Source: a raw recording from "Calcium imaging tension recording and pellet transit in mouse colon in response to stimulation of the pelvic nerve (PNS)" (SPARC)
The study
The collection was made to determine how pelvic nerve stimulation affects colonic motility. Colons from adult mice were excised, flushed and perfused with oxygenated Krebs-Ringer solution at 35 degrees. The work combines calcium imaging of cholinergic neurons, nitrergic neurons and interstitial cells of Cajal with tension recording and pellet transit.

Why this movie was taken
It is one of several recordings of nitrergic myenteric neurons, here in the middle colon. Grey is GCaMP6f, a calcium sensor (brighter when calcium rises), expressed in nitrergic (nNOS) neurons. Single widefield panel, so out-of-focus light is included; gamma 0.8, one contrast for the whole movie. The pelvic nerve was stimulated at 20 Hz; the 10 s in the file name is read as the duration, and the onset is not stated. There are 479 frames, each the mean of 5 raw frames, covering 0 to about 120 s (about 0.25 s per frame, if 0.05 in the file name means seconds per raw frame). Averaging can blur fast events. Scale is uncertain. Movement and bleaching are not corrected, so tissue shifts can change brightness at a fixed point. The recording was not chosen for its content and may be uneventful.

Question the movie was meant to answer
Do calcium signals in nitrergic myenteric neurons, or tissue movement, change during the recording with pelvic nerve stimulation, and if so where and when?

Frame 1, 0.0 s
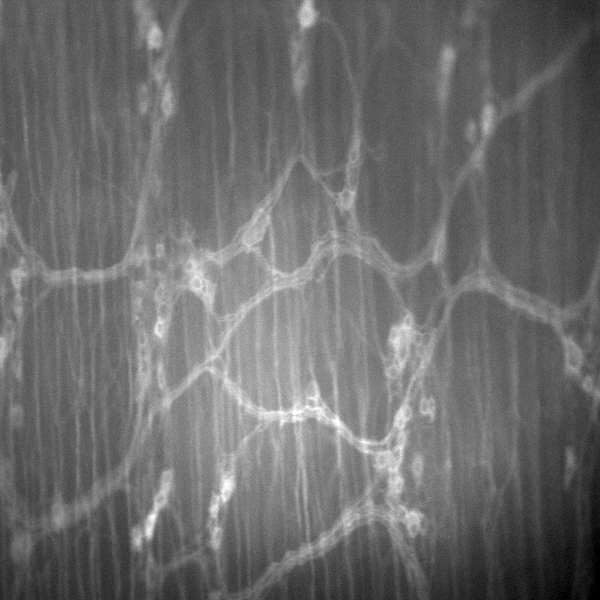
This is the myenteric plexus of the mouse colon, the nerve network between the two muscle layers, seen through its nitrergic neurons. Their GCaMP6f-filled cell bodies cluster in small ganglia, and bundles of their axons run in the branching strands that link the ganglia. The fine parallel fibres crossing the spaces between strands are probably motor axons running along the circular muscle, since the ganglia are elongated in the same direction, as is usual in mouse colon.

In other work, nitrergic neurons include inhibitory motor neurons and descending interneurons. Calcium entry during firing activates nNOS, and the nitric oxide released relaxes smooth muscle, acting on the muscle directly and through interstitial cells. The pelvic nerve carries parasympathetic drive to the colon, largely through nicotinic synapses, so 20 Hz stimulation tests whether that drive recruits this inhibitory population as well as excitatory pathways. In a published protocol of the same design, the nerve is stimulated 30 s into a 2 min recording (PMC11937701), so this opening is probably unstimulated baseline.

For now the network looks intact. Several cell bodies appear as bright rims around darker centres, as expected when the sensor stays out of the nucleus. Some ganglion cells and one central strand are brighter than others, but a single frame cannot separate higher calcium from more sensor, better focus or overlapping fibres. It serves as a reference for each cell's resting look.

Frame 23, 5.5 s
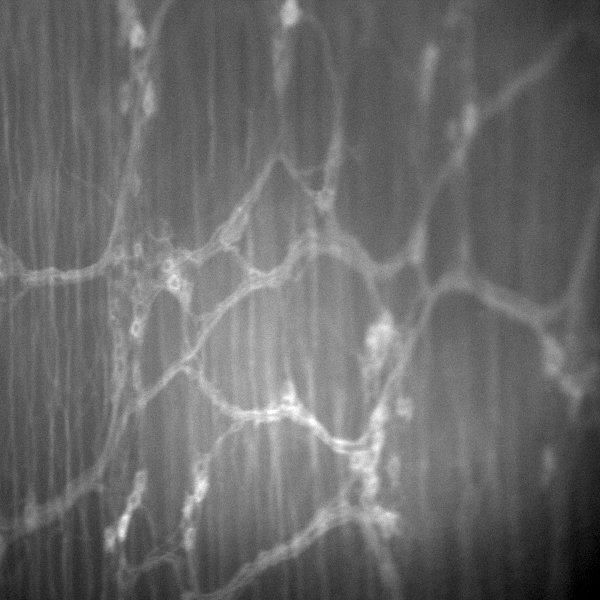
The muscle wall is moving, and the nitrergic neurons are already active beneath that movement. Once each ganglion is followed as it slides, many cell bodies flicker by about 1% of their brightness several times every few seconds, largely out of step with their neighbours, while strands and motor axons change far less. This is probably tonic firing: in other mouse mid-colon recordings nearly all nitrergic neurons show low-amplitude calcium activity near 0.8 Hz between contractions (PMC11937701).

The plexus slides one way across the circular axis until about 3 s, then reverses and passes its starting position by 5.5 s. Left-right spacing widens by about 3% and returns, so the patch is slightly stretched and released as well as carried; spacing along the circular axis hardly changes. Because the path follows the gut's long axis, longitudinal muscle is a likely driver, although circular contractions in neighbouring wall could also drag the patch.

The wall also moves in depth: central and right-hand ganglia and motor axons blur from about 3 s and only partly resharpen, while those on the left stay crisp, suggesting a tilt. Their slow fading is therefore focus loss, not evidence of falling calcium.

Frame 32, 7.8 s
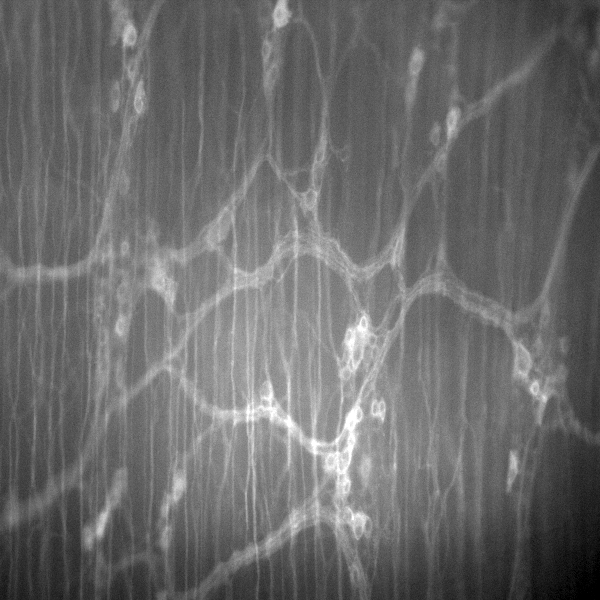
The wall keeps moving in the direction it took after about 3 s, and this patch now seems to shorten slightly along the gut's long axis. Right-hand and lower ganglia travel two to four times as far as those at the upper left, bringing left and right ganglia a few percent closer, while spacing along the circular axis hardly changes. This suggests local longitudinal muscle shortening as well as the passive carriage and stretch noted before, although tilt could contribute.

The tilt is reversing in focus too. From about 6.3 s, central and then right-hand nitrergic neurons resolve into rims around dark nuclei, and motor axons sharpen into thin lines, while left ganglia and strands blur. On the left, axons stay crisp beside the blurred strands, so they probably lie at a different depth, in the circular muscle.

The brighter central axons are therefore best explained by refocusing. The small, fast flicker of individual cell bodies goes on regardless of the slide, but no larger calcium response stands out above it.

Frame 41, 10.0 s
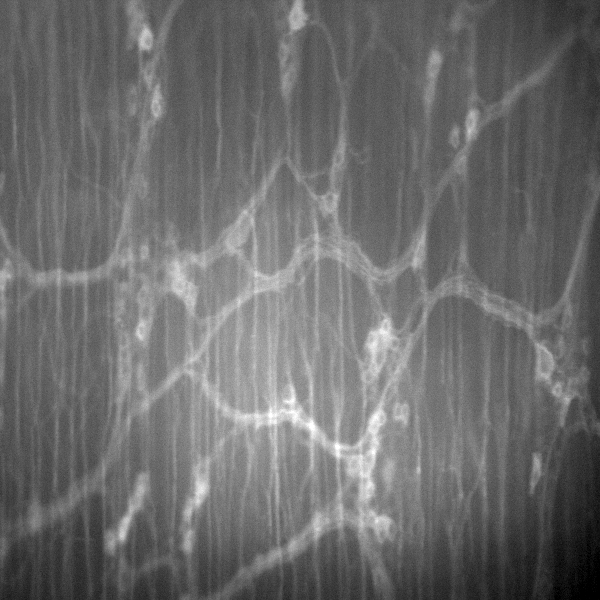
The wall reverses again, and the slight longitudinal shortening begins to undo. The plexus pauses until about 8.5 s, then slides back along the gut's long axis, mostly as a unit. Right-hand ganglia travel somewhat further than those at the upper left, so left-right spacing widens by about 1-2%. Longitudinal muscle in this patch is probably relaxing, or being stretched as the neighbouring wall pulls on it; the larger shared shift still points to forces outside the patch.

Depth changes with the slide. From about 9 s, central nitrergic neurons lose their crisp rims and motor axons broaden, while left ganglion cells sharpen as the axons beside them blur. This exchange supports separate depths for plexus and circular-muscle axons.

Dimming of the central ganglion and its axons therefore fits defocus better than falling calcium. Individual cell bodies still flicker faintly on a sub-second to few-second scale. The to-and-fro precedes the 30 s mark at which this protocol usually stimulates (PMC11937701), so it is most simply spontaneous.

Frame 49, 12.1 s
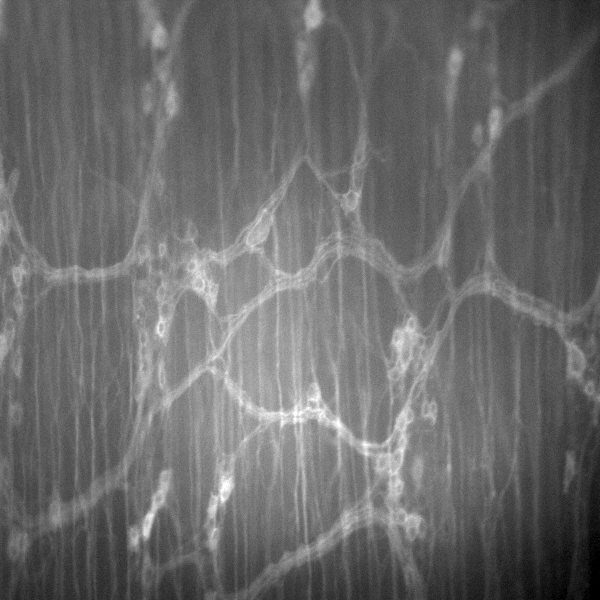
The wall keeps sliding back along the gut's long axis at a fairly steady pace, and this patch is now clearly lengthening. Right-hand and lower ganglia travel up to about twice as far as those at the upper left. Left-right spacing therefore grows by another 2-3%, roughly undoing the earlier shortening, while spacing along the circular axis hardly changes. Longitudinal muscle here is probably relaxing or being pulled out by the neighbouring wall. Nitric oxide could contribute to relaxation, but nothing here shows that nitrergic neurons have become more active than before.

The tilt now also runs along the circular axis. From about 11.3 s, left and central neurons regain rims around dark nuclei and their strands resolve into separate axon bundles, while ganglia at the upper and right edges blur. One cell in the lower-left ganglion looks brighter; it sharpens with its neighbours, so refocusing explains the sustained change. On top of that, lower-left and other cell bodies keep up their small individual flicker, at about the same strength as before, as expected of tonic firing.

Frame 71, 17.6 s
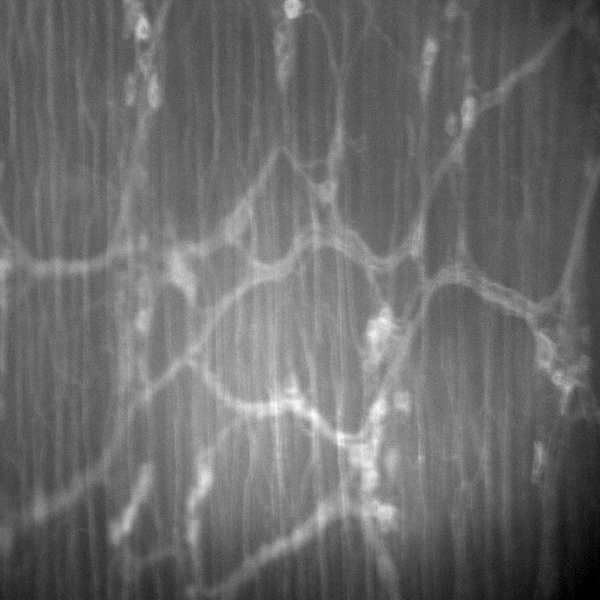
The wall turns again and longitudinal shortening returns, making the motion look rhythmic. Lengthening ends at about 13-14 s. The plexus then slides back and speeds up. Right-hand ganglia travel well over half as far again as those at the upper left, narrowing left-right spacing by about 3% from 12.1 s, with little change along the circular axis. Turns near 3, 8.5 and 14 s suggest a cycle of roughly 11-12 s. In other mid-colon recordings, small to-and-fro movements survive tetrodotoxin and coincide with calcium in circular muscle and interstitial cells, though at about 10 per minute, twice the rate here (PMC11937701). A muscle or interstitial-cell pacemaker is therefore a likely driver, and which muscle layer shortens is not shown.

The movement also tests the calcium signal: lower-left neurons brighten and sharpen until about 14.8 s, yet by 15.8 s, back in their 12.1 s position, they look much as they did then, so the slow change is refocusing. By 17.6 s they blur with the central ganglia, while upper and right-edge neurons sharpen. Even while the wall stands almost still around 13-14 s, cell bodies flicker by about 1%, several times more than strands, so this faster activity is not movement.

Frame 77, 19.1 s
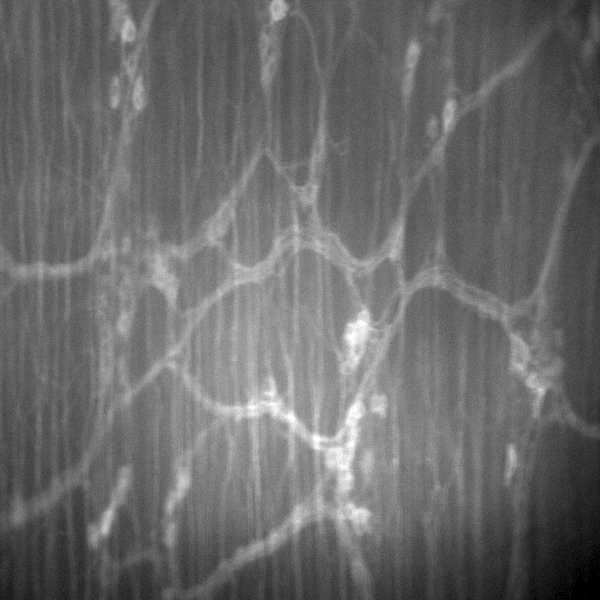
The longitudinal shortening continues, still carrying the patch the same way, while a quicker in-and-out movement of the wall rides on top of it. Right-hand and lower ganglia again travel up to about twice as far as those at the upper left. Left-right spacing falls by another 2% or so, with little change along the circular axis, so longitudinal muscle is probably still contracting here as well as pulling from outside.

The depth movement reverses around 18.3 s without interrupting the slide. The central ganglion and its strands first blur as motor axons sharpen, then by 19.1 s strands resolve into bundles and cell bodies regain their edges as those axons fade. This brief excursion is not locked to the roughly 11 s cycle. It may be buckling of the wall or weak circular muscle activity.

Central nitrergic neurons look brighter at the end, but the opposite change in nearby axons favours refocusing over a network-wide calcium rise. A small rise in the cell bodies could be hidden.

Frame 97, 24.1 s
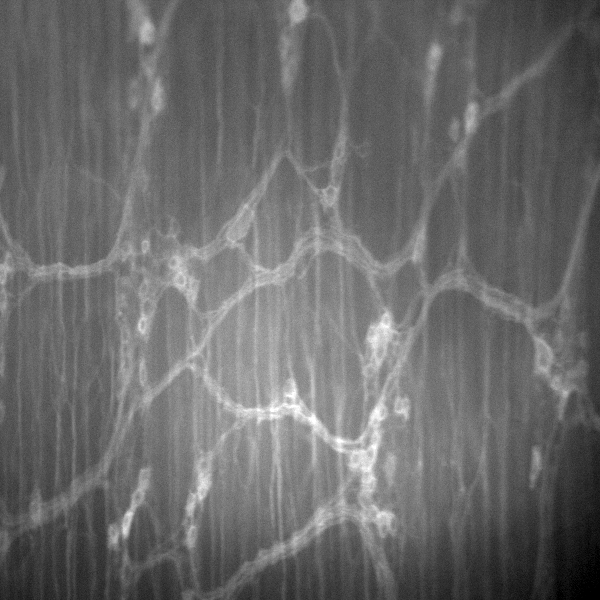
The wall completes another turn, and longitudinal shortening gives way to lengthening. Shortening continues until about 20.8-21.6 s, drawing left and right ganglia roughly another 1% closer. The plexus then slides back, picking up speed after 22 s. By 24.1 s that spacing has grown by about 2-3%, with right-hand ganglia travelling about 40% further than left ones. Longitudinal muscle here is probably relaxing or being pulled out by neighbouring wall. The shortening half lasted about 7 s rather than 5.5 s, so the rhythm persists but is not strictly regular.

Depth movement again outpaces the slide. Motor axons and right-hand neurons are crisp at 20.8 s, the central plexus blurs at 22.3 s, then left and central neurons regain rims around dark nuclei and strands split into axon bundles, while upper ganglia soften. As in the previous lengthening, this regional refocusing explains the slow brightness changes. The tonic flicker of individual nitrergic cell bodies continues at the same strength, with no clear synchrony across ganglia.

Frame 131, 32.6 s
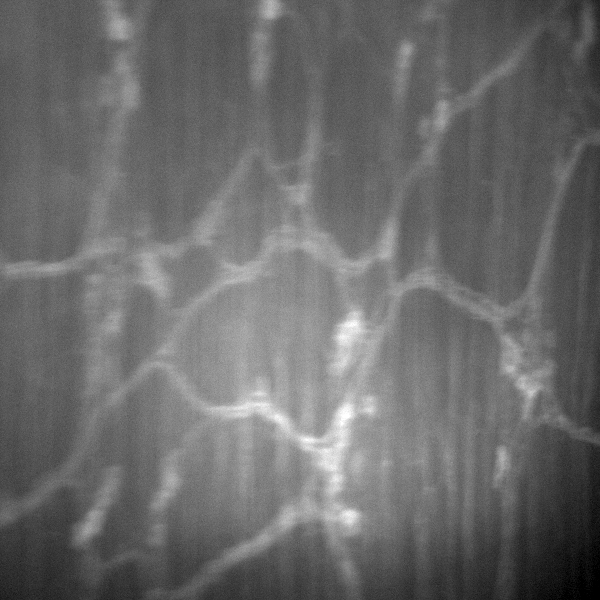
The wall finishes lengthening, turns at about 26-27 s and shortens again; then, just after 32 s, a fast pull begins. Left-right spacing widens another 4% or so, then narrows by about 4-5% by 29.9 s, with right-hand ganglia travelling about twice as far as upper-left ones. Longitudinal muscle is probably contracting here, and the turn fits the loose 11-13 s rhythm. The plexus nearly pauses around 30-32 s, then left and right ganglia move almost equally, so the pull now comes mainly from neighbouring wall.

The new shift is abrupt. At 32.6 s motor axons and ganglia smear along the gut's long axis, while strands running that way keep sharper edges, as fast movement within one averaged frame would produce. In the published protocol stimulation starts at 30 s (PMC11937701), and other recordings in this set also break into large movement at about 30-36 s. A pelvic-nerve-evoked contraction is therefore the likeliest reading, although this file carries no stimulus marker.

Motor axons stand out across the field at 29.9-31.1 s as the plexus blurs, so the focal plane has entered the circular muscle. Cell bodies flicker at baseline strength up to 32 s; no added response in the first 2 s after the presumed onset is visible.

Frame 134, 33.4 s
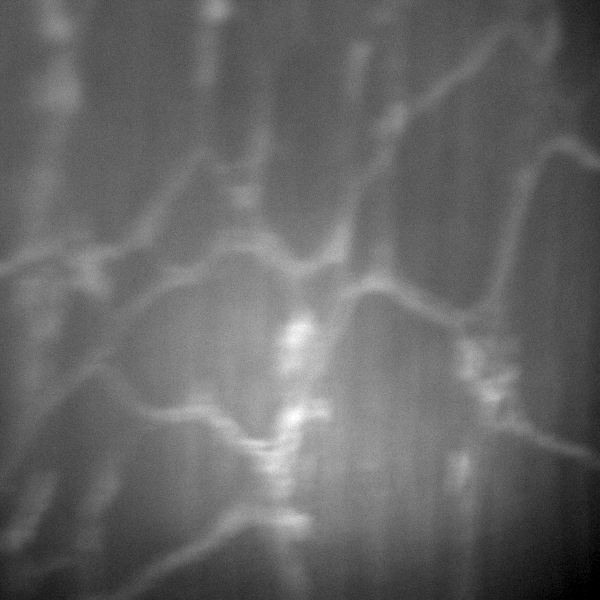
The plexus is now being pulled quickly along the gut's long axis, and the patch stretches as it goes. In under a second the nitrergic ganglia travel about a tenth of the field in the same direction as during the recent shortening, but the gradient has flipped: left-hand ganglia lead and travel up to half as far again as right-hand ones. Left-right spacing grows by about 5%, with little change along the circular axis. The source is therefore probably longitudinal muscle contracting beyond the left side, stretching this patch.

The movement continues through successive frames, so it is a sustained fast pull. It begins 2-3 s after the presumed 30 s stimulus onset, close to the 2.5 s latency reported for the contraction that first answers pelvic nerve stimulation, before the main propagating one (PMC11937701). That timing favours a nerve-evoked contraction over a spontaneous one that happened to start here.

Left strands and motor axons blur as the wall also shifts in depth. The central ganglion's neurons stay relatively bright, without a separable calcium rise; fast motion and defocus could hide one.

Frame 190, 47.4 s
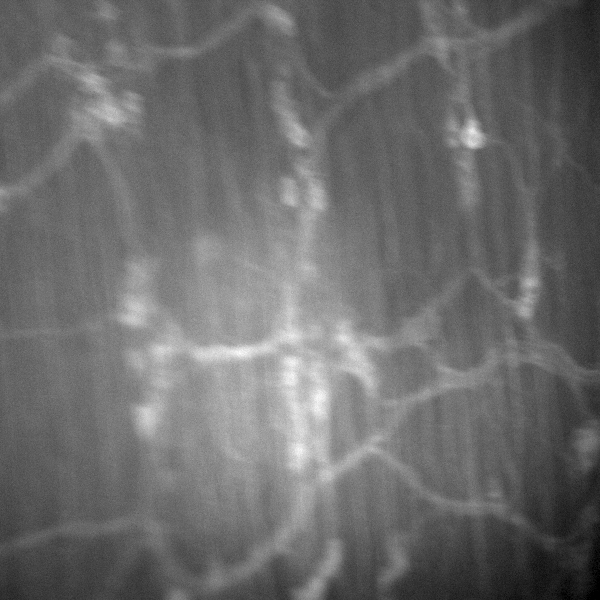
The contraction runs through two phases, and one nitrergic neuron shows a clear calcium rise. First, the fast pull carries the network along the gut's long axis by over a third of the field until about 37 s, while spacing along the circular axis widens slightly. The plexus then reverses, faster after about 43.4 s, bringing unseen ganglia in from the left, and at that moment the circular axis starts to shorten, by roughly a tenth by 47.4 s, as the plexus rotates. Circular muscle is therefore probably contracting now, after a first phase led by longitudinal muscle. Spontaneous neurogenic contractions show the same order, longitudinal muscle calcium first and circular muscle with the larger movement (PMC11937701).

The right-hand ganglion brightens at 36-40 s partly because it lies under the strongest light. But its uppermost neuron, a plain ring at 34.9 s, becomes a saturated, filled soma by 36.2 s and at 42-43 s still outshines its surroundings by about 90%, against 55% before 32 s, while the neighbour that had been brighter has faded. Uneven light or focus would not single out one cell, so its calcium has probably risen. In that study a minority of nitrergic neurons switch on just after contraction begins and others fall silent; whether others here fall silent cannot be read through the blur.

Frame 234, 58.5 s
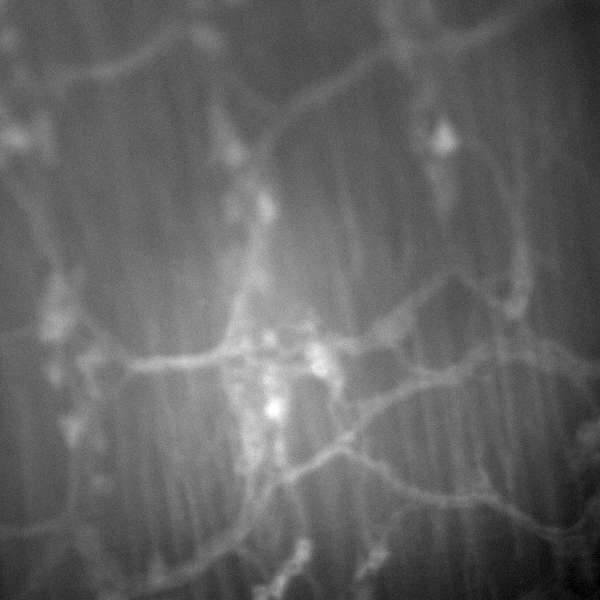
The wall is held contracted around the gut while its long axis is stretched, the deformation expected of sustained circular muscle contraction. Spacing along the circular axis falls a further 4% or so, to about 11% below its length at the start, and stays there from about 51 s to the end of this interval. Meanwhile left-right spacing, after a brief shortening to about 49.2 s, widens by roughly 20-25% by 58.5 s, even as the wall reverses near 51 and again near 55 s. Longitudinal muscle is probably relaxed or being pulled out as circular muscle shortens; tilt is unlikely to explain opposite, lasting changes along the two axes. This is still within the contraction that followed the presumed pelvic nerve train.

The wall also drifts in depth: motor axons sharpen first, then the plexus, whose neurons show rims around dark nuclei at 51-53 s, then both blur. This supports separate layers.

One neuron in the central column, bright at 51.2 s, stays intense while its neighbours blur and fade. Its contrast with its surroundings is no higher than the same cell showed before 30 s, so it is probably a sensor-rich cell at a depth that stays nearer focus rather than a newly activated one.

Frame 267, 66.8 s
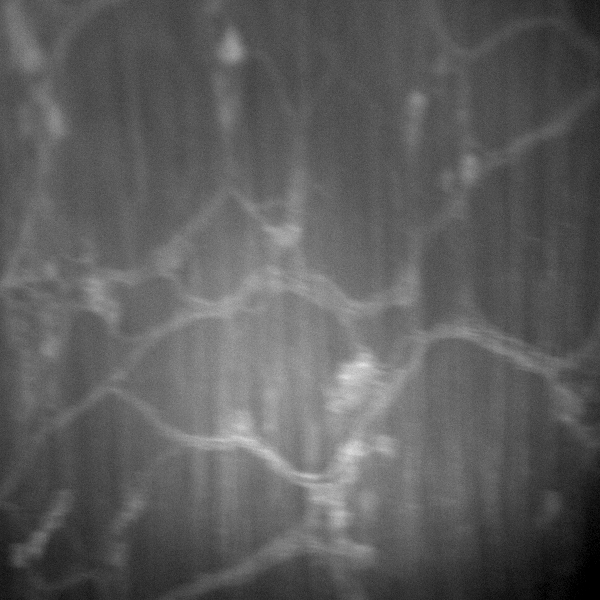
The circular contraction lets go and the stretched patch shortens back along the gut's long axis. From about 59 s spacing along the circular axis recovers by about 10%, mostly around 59-61 s and after 64 s, with a small setback near 63 s. Nitrergic ganglia slide by over a third of the field in the direction of the 33-37 s pull, right-hand and lower ones furthest, so left-right spacing falls by about 5-7%. Circular muscle is probably relaxing while longitudinal muscle recoils or contracts. In other work the final movement of such a contraction likewise carries the tissue back toward its original place as the muscle relaxes (PMC11937701). The slide is therefore better read as the relaxing end of the same response than as a new contraction. Nitric oxide could aid that relaxation, but the neurons' firing cannot be read here.

The intense neuron in the central column stays bright to about 60 s, then dims by 61.3 s as the whole plexus smears with the slide. Since its contrast had not risen above its earlier level, blur explains the dimming without a fall in calcium. The right-hand ganglion brightens as it enters the well-lit centre, with its cells smeared by fast motion, so its brightening needs no calcium rise.

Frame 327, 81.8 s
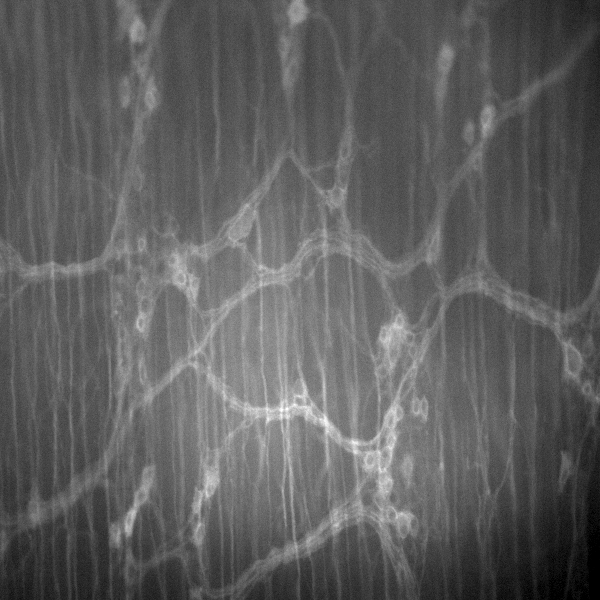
The large contraction ends and the wall settles near its earlier length. The slide continues to about 68 s, then nitrergic ganglia come back along the gut's long axis and shift sideways, with left-hand ganglia travelling furthest and those at the far right ending almost where they began. Left-right spacing falls by about 17%, mostly by 71.8 s, while circular spacing gains only a few percent, back to its starting value. The whole response has lasted about 40 s, close to the 40 s reported for contractions evoked by pelvic nerve stimulation (PMC11937701). The patch then sways gently, turning again near 77 s.

As fast motion ends, neurons resolve into rims around dark nuclei and motor axons into thin lines across the field. Near 79 s the axons stay crisp while strands soften, again fitting separate layers.

This is the clearest view yet for calcium. No neuron shows a large transient, but cell bodies still flicker more than strands do, by about 0.7-0.8% rather than the 1.1% measured in similarly still, sharp moments before 30 s. Several cells are reduced by half or more, others hardly at all. Nitrergic tonic activity is therefore probably dampened after the contraction. In other work it stops during contractions in many of these neurons and returns only afterwards.

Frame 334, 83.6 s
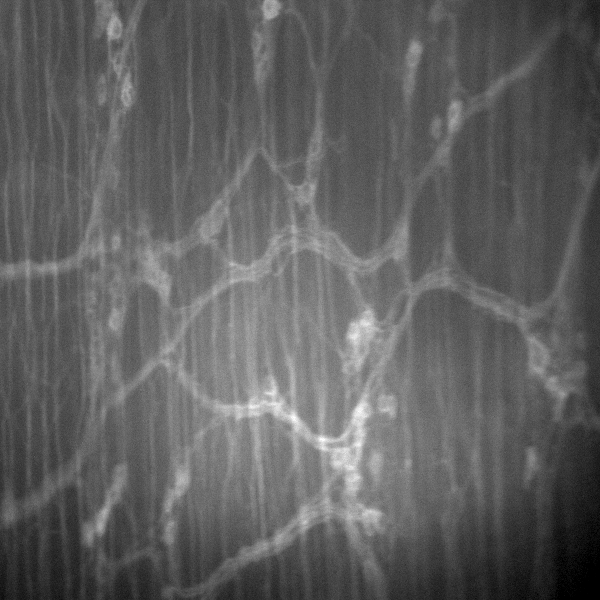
The quiet spell ends as the wall slides along the gut's long axis again, in the direction of the early shortening phases, and the patch shortens. The nitrergic network travels about a twentieth of the field in under 2 s, a little faster after 82.3 s. Right-hand ganglia move about a third further than upper-left ones, so left-right spacing falls by about 2-3%, while circular spacing hardly changes. This repeats the pattern of the early rhythmic shortenings, so longitudinal muscle is probably contracting both here and in neighbouring wall. Because circular length does not change, it looks more like that rhythm returning than another large contraction.

The wall tilts as it slides. Central and lower neurons lose their dark nuclei and nearby motor axons broaden from about 82.3 s, while upper-left neurons keep their rims. Central-right ganglion cells now look more uniformly bright, but merging rims and movement toward the better-lit centre explain that without a calcium rise. The small tonic flicker of cell bodies stays weaker than before 30 s.

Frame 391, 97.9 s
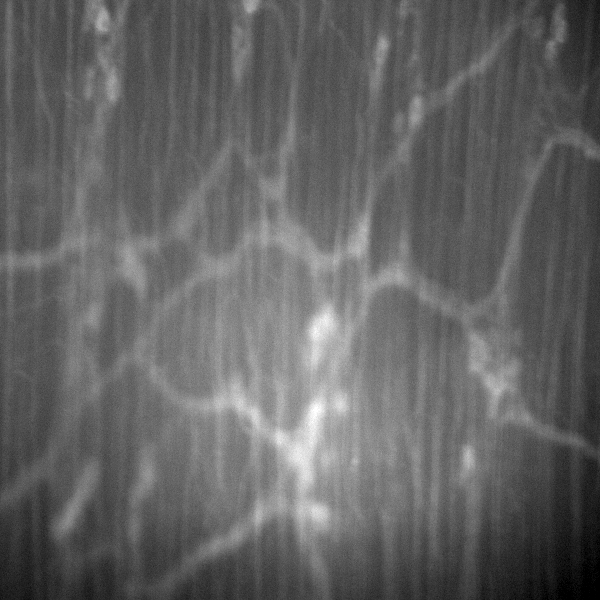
The slower rhythm has returned, and its latest shortening speeds up. Left-right spacing between nitrergic ganglia falls by about 4-6% until roughly 88 s, recovers by about 93 s, then falls by about 8-9%, mostly after 95.4 s. Right-hand ganglia travel furthest, while circular spacing hardly changes. Longitudinal muscle is therefore probably contracting here again, with neighbouring wall adding to the shift. Shortening phases beginning about 12 s apart match the early movement, so the 83.6 s slide was one cycle. Return of the same rhythm before and after the large contraction favours ongoing motor activity that the response interrupts.

Tonic activity recovers alongside it. The flicker of individual nitrergic cell bodies, still weak around 86-87 s, is back near its early strength by about 92 s, without larger transients.

The wall moves in depth too: motor axons are crisp at 85.9 s, then the plexus at 88.4 s, when neurons show clear rims. By 97.9 s most neurons and strands blur, so the diffuse glow over the central ganglion is no evidence of calcium entry, though a small rise could be hidden.

